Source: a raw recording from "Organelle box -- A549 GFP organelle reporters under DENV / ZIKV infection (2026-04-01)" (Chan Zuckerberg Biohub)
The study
Live human lung adenocarcinoma cells (A549), each well carrying one GFP-tagged organelle marker (SEC61B, TOMM20, EEA1 or CLTA), were imaged in 3D every 6 h on a spinning-disk confocal, uninfected or infected with Dengue or Zika virus, two wells per condition.

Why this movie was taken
It is one of 18 uninfected control fields (wells A1 and A2) with the SEC61B marker, for comparison with the infected wells; this field is from well A2 and was not chosen for what it shows. Left: GFP-SEC61B, marking endoplasmic reticulum, as a maximum projection that may not span the whole cell depth; gamma 0.7, fixed contrast, and the brightest parts can saturate. Right: label-free phase, one plane, reconstructed from brightfield. 0.352 µm per pixel. There are only 4 frames, at 0, 6, 12 and 18 h after the first; filming began a few hours after virus was added to the infected wells. Cells can move, divide or detach unseen between frames. Bleaching, drift and focus are not corrected. Fields of one well may overlap and are not independent replicates.

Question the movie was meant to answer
Without virus, do the endoplasmic reticulum signal, cell shape and cell number change over 18 h, and if so how?

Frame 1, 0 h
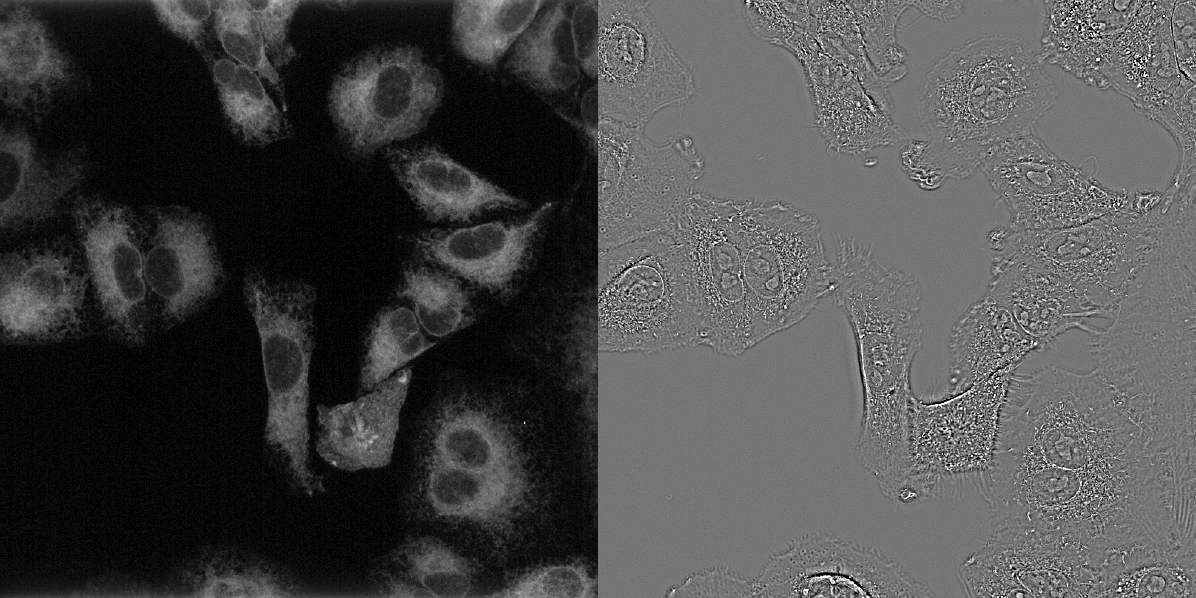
These A549 cells are adherent, lung-derived epithelial cancer cells that crawl, spread and divide on the substrate. GFP-SEC61B is a subunit of the Sec61 channel, through which new secretory and membrane proteins enter the endoplasmic reticulum (ER), so it outlines one continuous membrane system: nuclear envelope, dense perinuclear ER and peripheral network. Dengue and Zika viruses are known to translate and replicate on ER membranes and remodel them. This uninfected field asks how much the ER, cell shape and cell number change over 18 h without virus.

Most cells now look like healthy interphase cells. SEC61B rims dark nuclei, some already indented or lobed, is densest around them and thins into a lacy mesh outward, while phase shows flat lamellae extending beyond the detectable ER. The cells form loose islands with about a third of the substrate free, leaving room to migrate and proliferate. Closely paired nuclei in a few places could be recent daughters or binucleate cells; one frame cannot distinguish these. Signal varies between cells, probably through expression or thickness, or the projection's limited depth.

One angular cell has probably entered mitosis. It has lost its nuclear rim, its SEC61B forms bright patches around a small dark area instead of a perinuclear mesh, and phase shows rod-like bodies radiating from its centre, as in a prometaphase chromosome rosette. Fine fibres around its edge fit the margin retraction and retraction fibres of mitotic entry in other cells [PMC9106588]. Without a DNA marker, stress or early death remains a weaker alternative.

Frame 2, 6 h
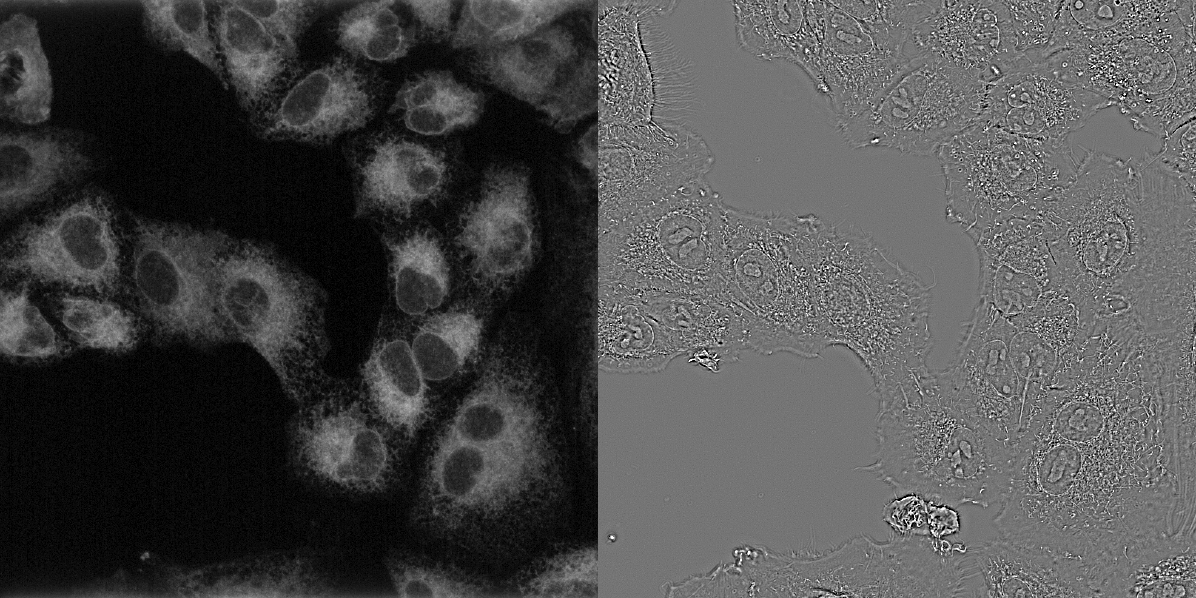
The cells close their gaps by crawling and spreading, and free substrate falls from about a third to a quarter of the field. The left-hand group, whose lamella already touched the central cells at its tip, now joins them through a broader, ER-filled bridge, and the right-hand cells form a more continuous sheet. The ER moved with its interphase cells and stayed organised, with SEC61B still rimming nuclei, dense beside them and reticular toward the margins, and no field-wide change in brightness.

A cell at the upper left edge is probably in mitosis. Its SEC61B has no smooth nuclear rim but packs around dark central spaces crossed by finger-like strands, phase shows thick rods there, and long retraction fibres fringe its edge. In other human cells, GFP-Sec61β is likewise packed outside a spindle-sized, membrane-free zone [PMC9066052].

The number of visible nuclei is about the same, near 25. Two small, bright cells lie where the left island had one, plausibly daughters. The angular, probably mitotic cell is gone; a spread cell with a lobed nucleus and a touching pair with ER on opposite sides lie near its place. Either could include its progeny, although a similar pair was already there. Refractile clumps lacking SEC61B nearby mean death is not excluded. The large cell with two nuclei still shares one ER, favouring binucleation.

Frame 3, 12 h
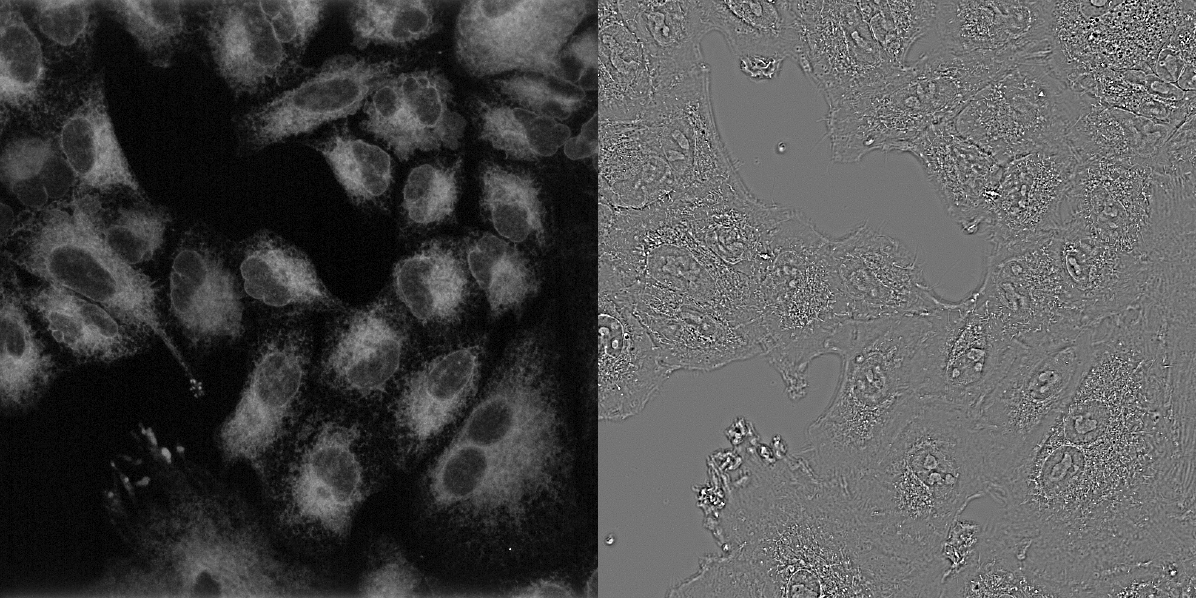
The cells are still closing the gaps between islands and growing more crowded. Free substrate halves again to about 13% of the field, the bridge has become a broad sheet in phase, and visible nuclei rise from about 25 to the mid-thirties, cut cells at the edges included. No mitotic figure is visible now, and the dividing-looking cell at the upper left has gone; two interphase cells near its place could be its daughters, but migration into view fits too. The touching pair can no longer be identified with confidence, but the two-nucleus cell still shares one ER, strengthening the case for binucleation.

The ER keeps its organisation as cells move: SEC61B rims nuclei and stays reticular outward, without field-wide dimming or brightening. In many central cells the dense ER lies to one side of the nucleus, probably from polarised crawling. Some nuclei are indented or lobed, as several were when the cells were sparser, so crowding alone does not explain them. One left-hand cell draws ER into a long, thin process ending in bright puncta, probably a trailing tail.

The large cell at the lower edge has spread roughly 35 µm into the open substrate. Refractile clumps at its margin carry bright SEC61B, as one small clump on the lower cell margin did at 6 h but the larger clumps did not; they could be blebs, retracting membrane or adhering cell fragments. Such bright peripheral patches therefore occur without virus.

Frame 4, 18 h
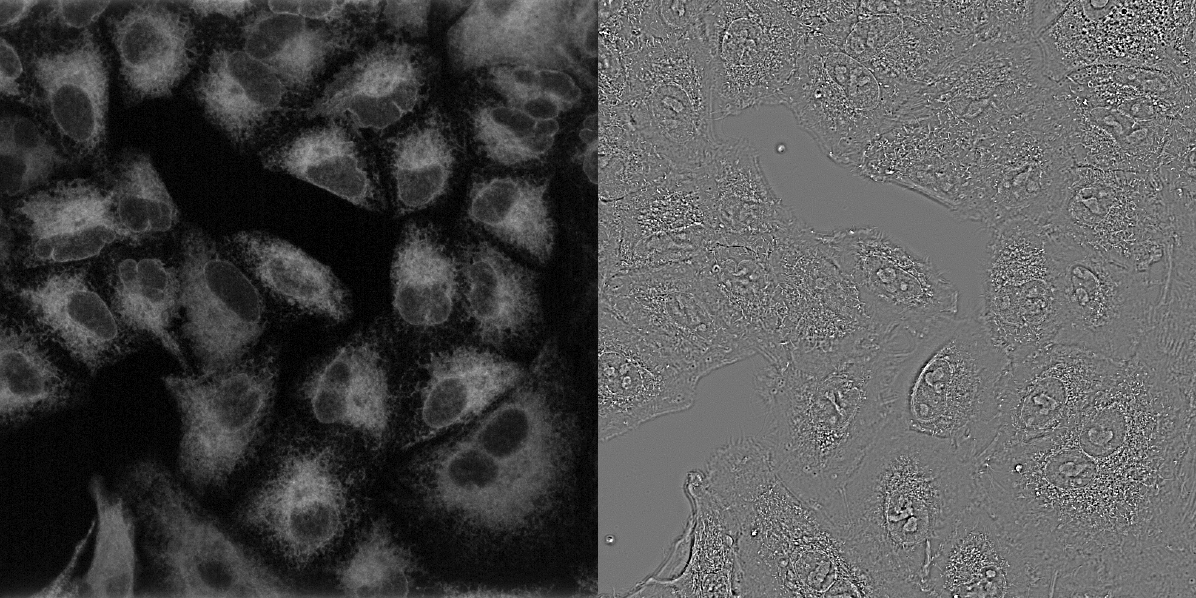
The sheet keeps rearranging by crawling and spreading rather than clearly gaining cells. Free substrate shrinks further, from about 13% to 8% of the field, mostly because cells have advanced into the upper end of the central gap. Yet the polarised cell beside it has lost its tail and become spindle-shaped, and the gap now reaches slightly farther, by about 5 µm, between it and its right-hand neighbours. Visible nuclei are about as numerous as at 12 h, with no mitotic figure; exchange across the field edges could hide division or loss.

SEC61B still rims most nuclei and thins into a mesh, without field-wide brightening. If neighbours are matched correctly, dense ER beside several nuclei has shifted from one flank to another, probably tracking repolarisation. Lobed nuclei persist, so neither feature requires virus. The two-nucleus cell still shares one ER, further supporting binucleation.

The long ER process with its bright tip is gone, but a left-hand cell with a lobed nucleus now points a shorter ER-filled process at nearly the same place, so either the tail has shortened or a neighbour has formed its own. The bright marginal clumps are gone. Near their former site, a narrow cell has a thick, curled edge, suggesting retraction. Over 18 h, shape and contacts changed far more than interphase ER organisation.

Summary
A549 epithelial cells fill their substrate by crawling, spreading and exchanging contacts, and each cell's ER is carried along and rearranged with it. GFP-SEC61B marks this continuous membrane system: nuclear envelope, dense perinuclear ER and a thinner peripheral mesh. Free substrate fell from about 33% of the field at 0 h to 25%, 13% and 8% at 6, 12 and 18 h. By 6 h an ER-filled bridge joined two islands that had barely touched, and by 12 h it had become a broad sheet. At 18 h cells had advanced into the upper gap, while a cell that lost its tail left its lower tip slightly longer.

Individual cells changed more than the population's ER did. An angular cell at 0 h and another at the upper left edge at 6 h had lost the nuclear rim and interphase ER pattern, with rod-like central bodies and retraction fibres; both were probably mitotic, and neither was recognisable one frame later. A long ER-filled tail and bright marginal clumps appeared at 12 h; by 18 h only a shorter process pointed to the tail's place. A large two-nucleus cell persisted throughout. Dense ER often lay to one side of the nucleus, probably reflecting polarity.

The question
The movie answers this partly. The interphase ER's basic organisation did not visibly change: SEC61B rims most nuclei and forms a peripheral mesh in all four frames. Its typical brightness in ER-rich regions stayed within about 4%, although bleaching, focus and projection depth are uncorrected. The clear ER reorganisation was confined to the two probably mitotic cells, a change to separate from viral remodelling. Cell shape clearly changed, through spreading, elongation and retraction. Visible nuclei, cut cells included, were about 25 at 0 and 6 h and in the mid-thirties at 12 and 18 h. Division probably contributed, but no cell was followed through it and migration into view cannot be separated. One field cannot represent all the controls.

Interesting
1. *A stable two-nucleus cell.* Its paired nuclei share one ER in every frame, which fits earlier failed cytokinesis or cell fusion. I am fairly sure it is binucleate, but not of its origin. A membrane dye in 3D would confirm it; frequent imaging with a histone reporter could reveal how such cells arise and whether they divide.

2. *Mitosis in barely rounded cells.* The two probably mitotic cells stayed angular, and at 6 h the ER was packed around dark spaces, like the membrane-free spindle zone seen with GFP-Sec61β in other human cells [PMC9066052]. I am fairly confident of mitosis at 6 h, less at 0 h. A histone reporter imaged every few minutes would settle it and show the daughters.

3. *Lobed nuclei.* Indented or multilobed outlines occur in every frame, including sparse cells at 0 h, and several adjoin in one or two overlapping upper-right cells at 18 h. Migration or abnormal mitosis could explain them; crowding alone cannot. I am confident of the shapes, not the cause. Lamin and DNA imaging, with and without myosin inhibition, would help.

4. *Two kinds of refractile clump.* The largest at 6 h lack detectable SEC61B, while a small one at the lower cell margin at 6 h and several there at 12 h carry it brightly. They may be dead-cell remnants and ER-containing blebs or retracting membrane, respectively; confidence is low. Minute-scale 3D imaging with membrane and viability dyes could distinguish these.

